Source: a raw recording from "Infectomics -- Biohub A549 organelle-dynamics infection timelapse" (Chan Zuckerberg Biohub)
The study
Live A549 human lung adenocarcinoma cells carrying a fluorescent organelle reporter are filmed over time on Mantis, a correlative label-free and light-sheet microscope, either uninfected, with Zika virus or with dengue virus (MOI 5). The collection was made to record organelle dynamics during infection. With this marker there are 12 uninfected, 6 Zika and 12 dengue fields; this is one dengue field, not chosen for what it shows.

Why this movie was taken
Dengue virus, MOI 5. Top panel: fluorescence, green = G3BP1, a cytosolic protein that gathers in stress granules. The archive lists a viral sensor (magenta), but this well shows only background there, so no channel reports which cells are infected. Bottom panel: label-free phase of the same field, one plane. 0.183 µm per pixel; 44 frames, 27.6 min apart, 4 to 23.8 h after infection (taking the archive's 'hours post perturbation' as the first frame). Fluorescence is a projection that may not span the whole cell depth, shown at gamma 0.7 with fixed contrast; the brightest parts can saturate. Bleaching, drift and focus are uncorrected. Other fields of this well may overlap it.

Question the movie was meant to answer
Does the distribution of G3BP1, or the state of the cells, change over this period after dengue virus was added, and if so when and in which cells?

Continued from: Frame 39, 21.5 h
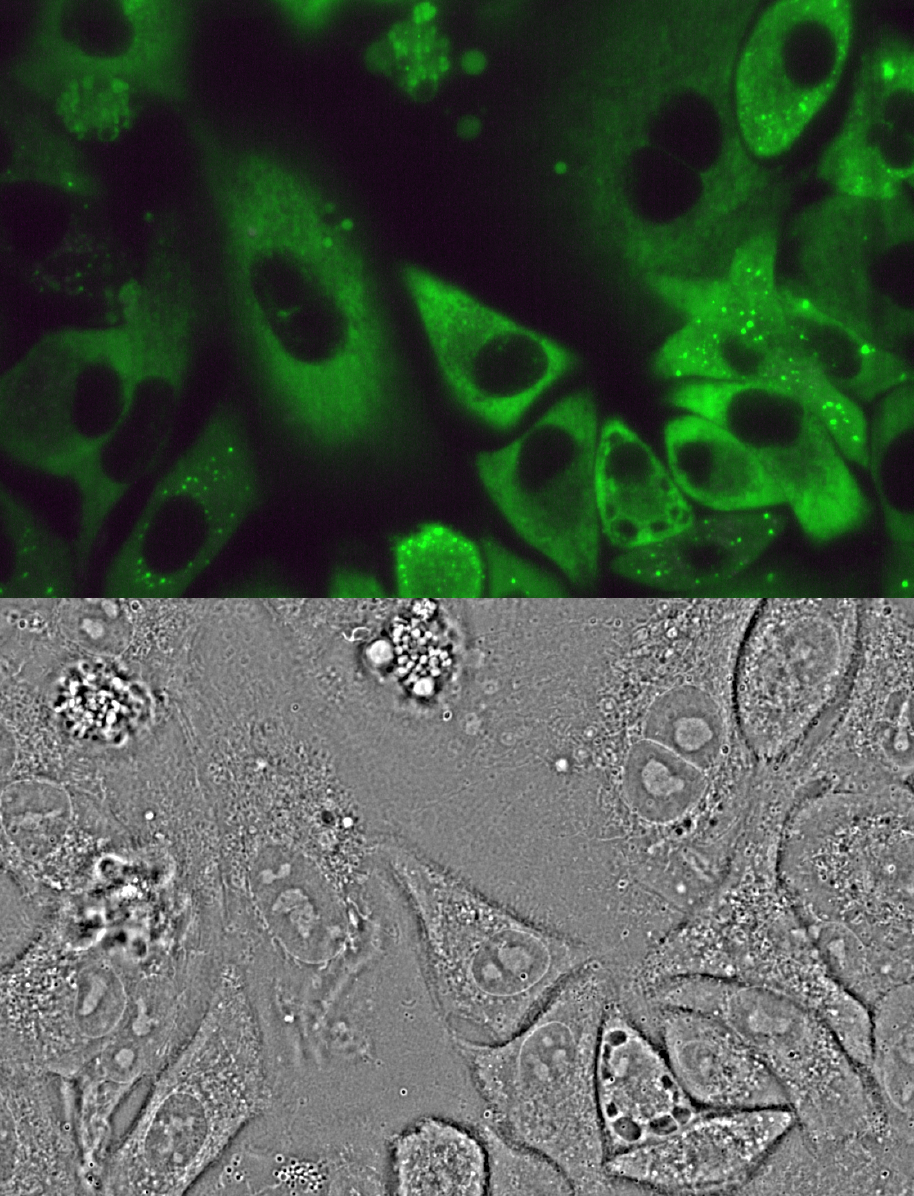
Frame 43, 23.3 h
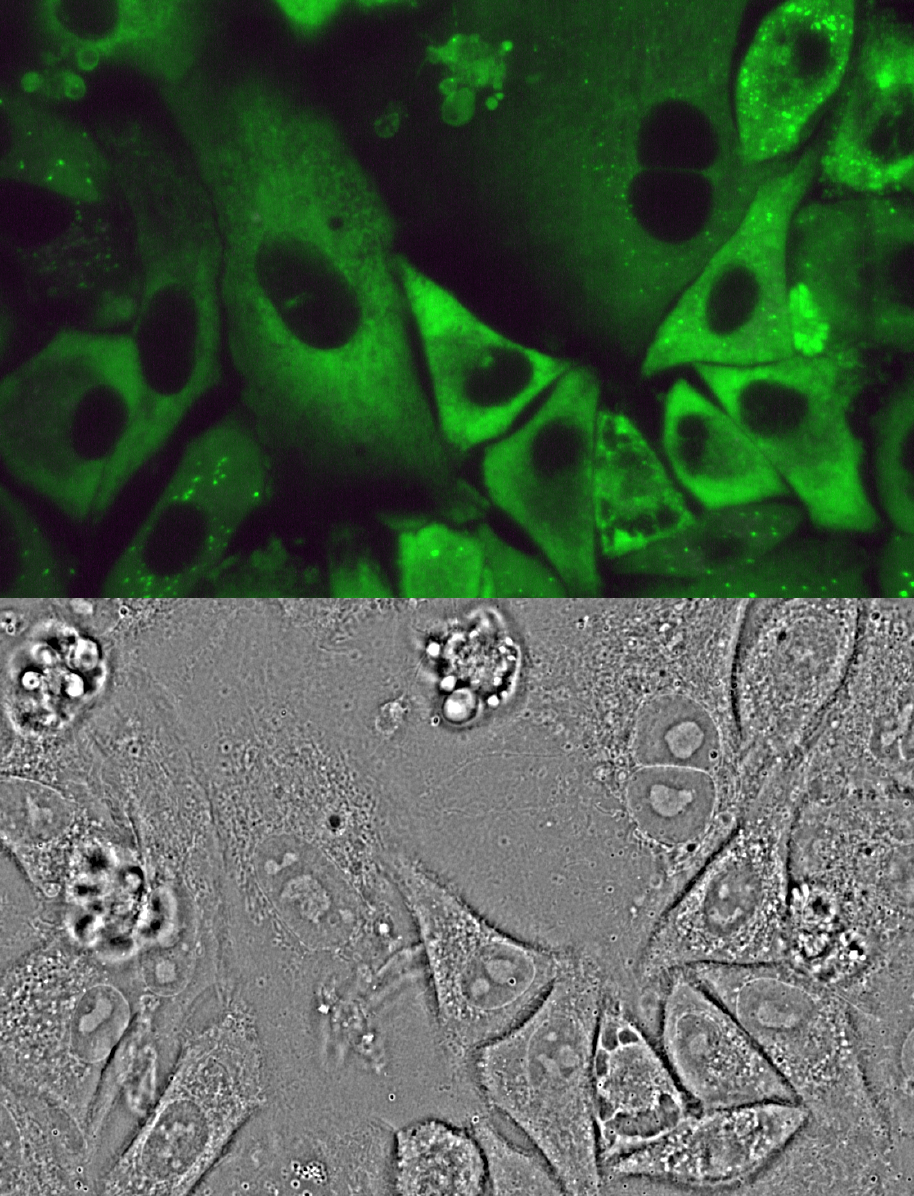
The very spread cell with paired nuclei, the main holdout, now appears to mount a granule response. Fine puncta dot its cytoplasm by 22.0 h, persist through 22.9 h and are sparse by 23.3 h, while both nuclei stay intact. A focus shift at 22.0 h may sharpen their onset. At about 0.65 µm they are as small as the first responder's, so RNase L-dependent bodies remain as plausible as stress granules.

A cell overlapping the forked cell dies: by 22.0 h it blebs around its nucleus and loses its tail, and by 22.4 h it is a compact, G3BP1-bright mass, probably apoptotic. The punctate tail probably belonged to it, making this another death after visible granules. The forked cell survives, and its own puncta fade gradually to a few by 23.3 h.

In the vacuolated cell, the basal vacuoles enlarge or merge, its nucleus becomes indistinct, and by 23.3 h its G3BP1 is ragged and patchy. It is probably failing, without clear lysis. The oval cell's granules instead multiply and enlarge, so granule responses remain unsynchronised.

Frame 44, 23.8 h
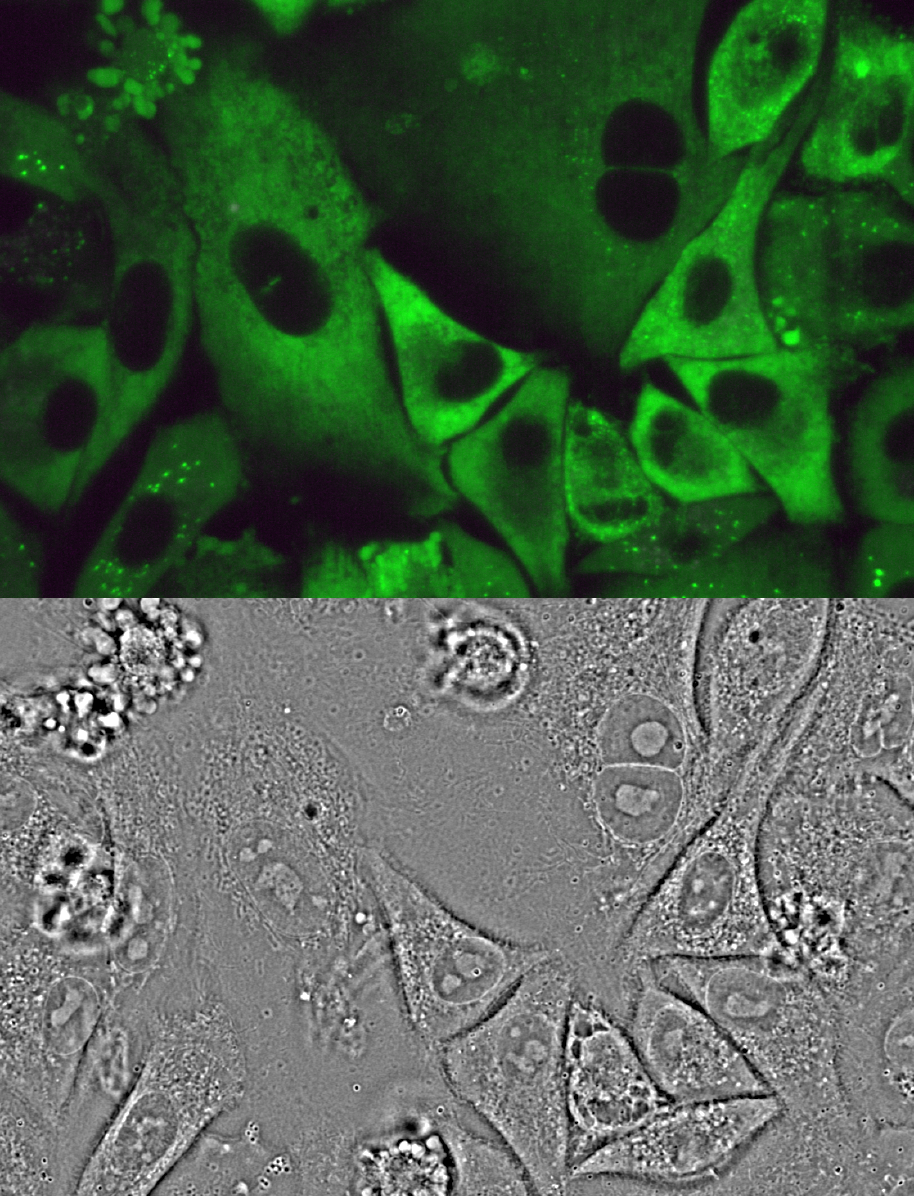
Two more granule responders die as the movie ends. The compact lower-edge responder, smooth-margined at 23.3 h, is ringed by blebs at 23.8 h and its G3BP1 is patchy, so its second granule episode ends in probable apoptosis hours after it first rounded. The far upper-left cell, granular from 18.3 h and later diffuse, gives way to a blebbed mass with G3BP1-filled blebs, contracting within one interval. The older corpses beside the forked cell and at top centre lose much of their G3BP1, through leakage or detachment from the focal plane.

The vacuolated cell stays attached and regains a smoother G3BP1 rim, but thin septa still divide its basal vacuoles, so neither lysis nor complete fusion is evident. The oval cell's granules largely disperse, while the dim cells nearby show clearer puncta, though focus may contribute.

Overall, G3BP1 stays diffuse until about 11 h, then condenses asynchronously and often reversibly. Granules rise in dengue fields from two wells but not in three uninfected fields, so the change goes with dengue exposure. Deaths follow in some responders, but without an infection readout the cause in any one cell remains unproven.

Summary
G3BP1 is normally dispersed in the cytosol. When translation initiation stalls, it condenses with released mRNA into stress granules, and these dissolve as translation recovers or as cell physiology fails. From 4 to about 11 h, these A549 cells keep G3BP1 largely diffuse while they crawl and divide. The two bright neighbours divide by 9.5 and 11.4 h, and a dim cell by 15.1 h. The first clear granules form in the upper-left cell at 11.4 h. Several cells respond at 13.2–14.1 h and others follow until the end, often within one interval. Some recover: the round spread cell assembles granules by 18.7 h and is diffuse again by 21.0 h. Others die with blebbing, including the first responder (13.7 h), the left responder (16.9–17.8 h), probably the upper cell (18.3 h), the top-centre cell (19.7 h), and the lower-edge and far upper-left cells (23.8 h). Dengue RNA sensed by PKR could drive the granules, although dengue often blocks that route (PMC5225315). RNase L is an alternative: dengue often activates it in A549 cells (PMC8177694), and it makes small G3BP1 bodies distinct from stress granules (PMC7008361). The movie shows neither step.

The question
The movie answers this partly. It clearly shows that G3BP1 distribution changes: it is smooth in most cells at 4.0 and 8.6 h, and punctate in several by 14.1 h. At 19.2 h the round spread cell is full of granules, and at 23.8 h it is diffuse while the tapered lower-left cell still has puncta. Cell state also changes, with blebbing deaths from 13.7 h and vacuolation from 21.0 h. The changes are asynchronous, and some cells never show lasting granules. Three uninfected fields show no rise in puncta over the same hours, whereas another field of this well rises from about 11 h and one of a second dengue well from about 15–16 h. The change therefore goes with dengue exposure rather than with imaging alone. Deaths were not counted in the controls, where occasional blebbing cells also occur. The movie cannot say which responders are infected. Focus shifts and the limited projection make weak puncta and exact granule loss uncertain.

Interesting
1. Sister cells respond at different times. The wedge-shaped bright daughter is granular at 14.1 h while its lens-shaped sister stays diffuse until 16.4 h, about 2.3 h later. Unequal viral RNA or dsRNA-sensor signalling could explain this. The delay is clear, the cause is not. Lineage tracking with a viral RNA reporter, phospho-eIF2α staining and an RNase L activity readout would test it.

2. Vacuoles follow a resolved granule episode. The vacuolated cell is the wedge-shaped daughter, granular at 14.1 h and diffuse at 19.2 h. Early granules could mark cells that later lose membrane homeostasis, or the two could be unrelated. The vacuoles are clear, but a link is a guess from one cell. ER and endosome markers, viral antigen staining and counts in uninfected wells would test it.

3. The round cell keeps a G3BP1 band or streak across its nucleus from 4.0 to 23.8 h, through granule assembly and loss. Its persistence favours a cytoplasm-filled nuclear fold over a granule, with moderate confidence. A lamin or nuclear-envelope marker and full-depth imaging would distinguish a fold from a true nuclear G3BP1 structure.

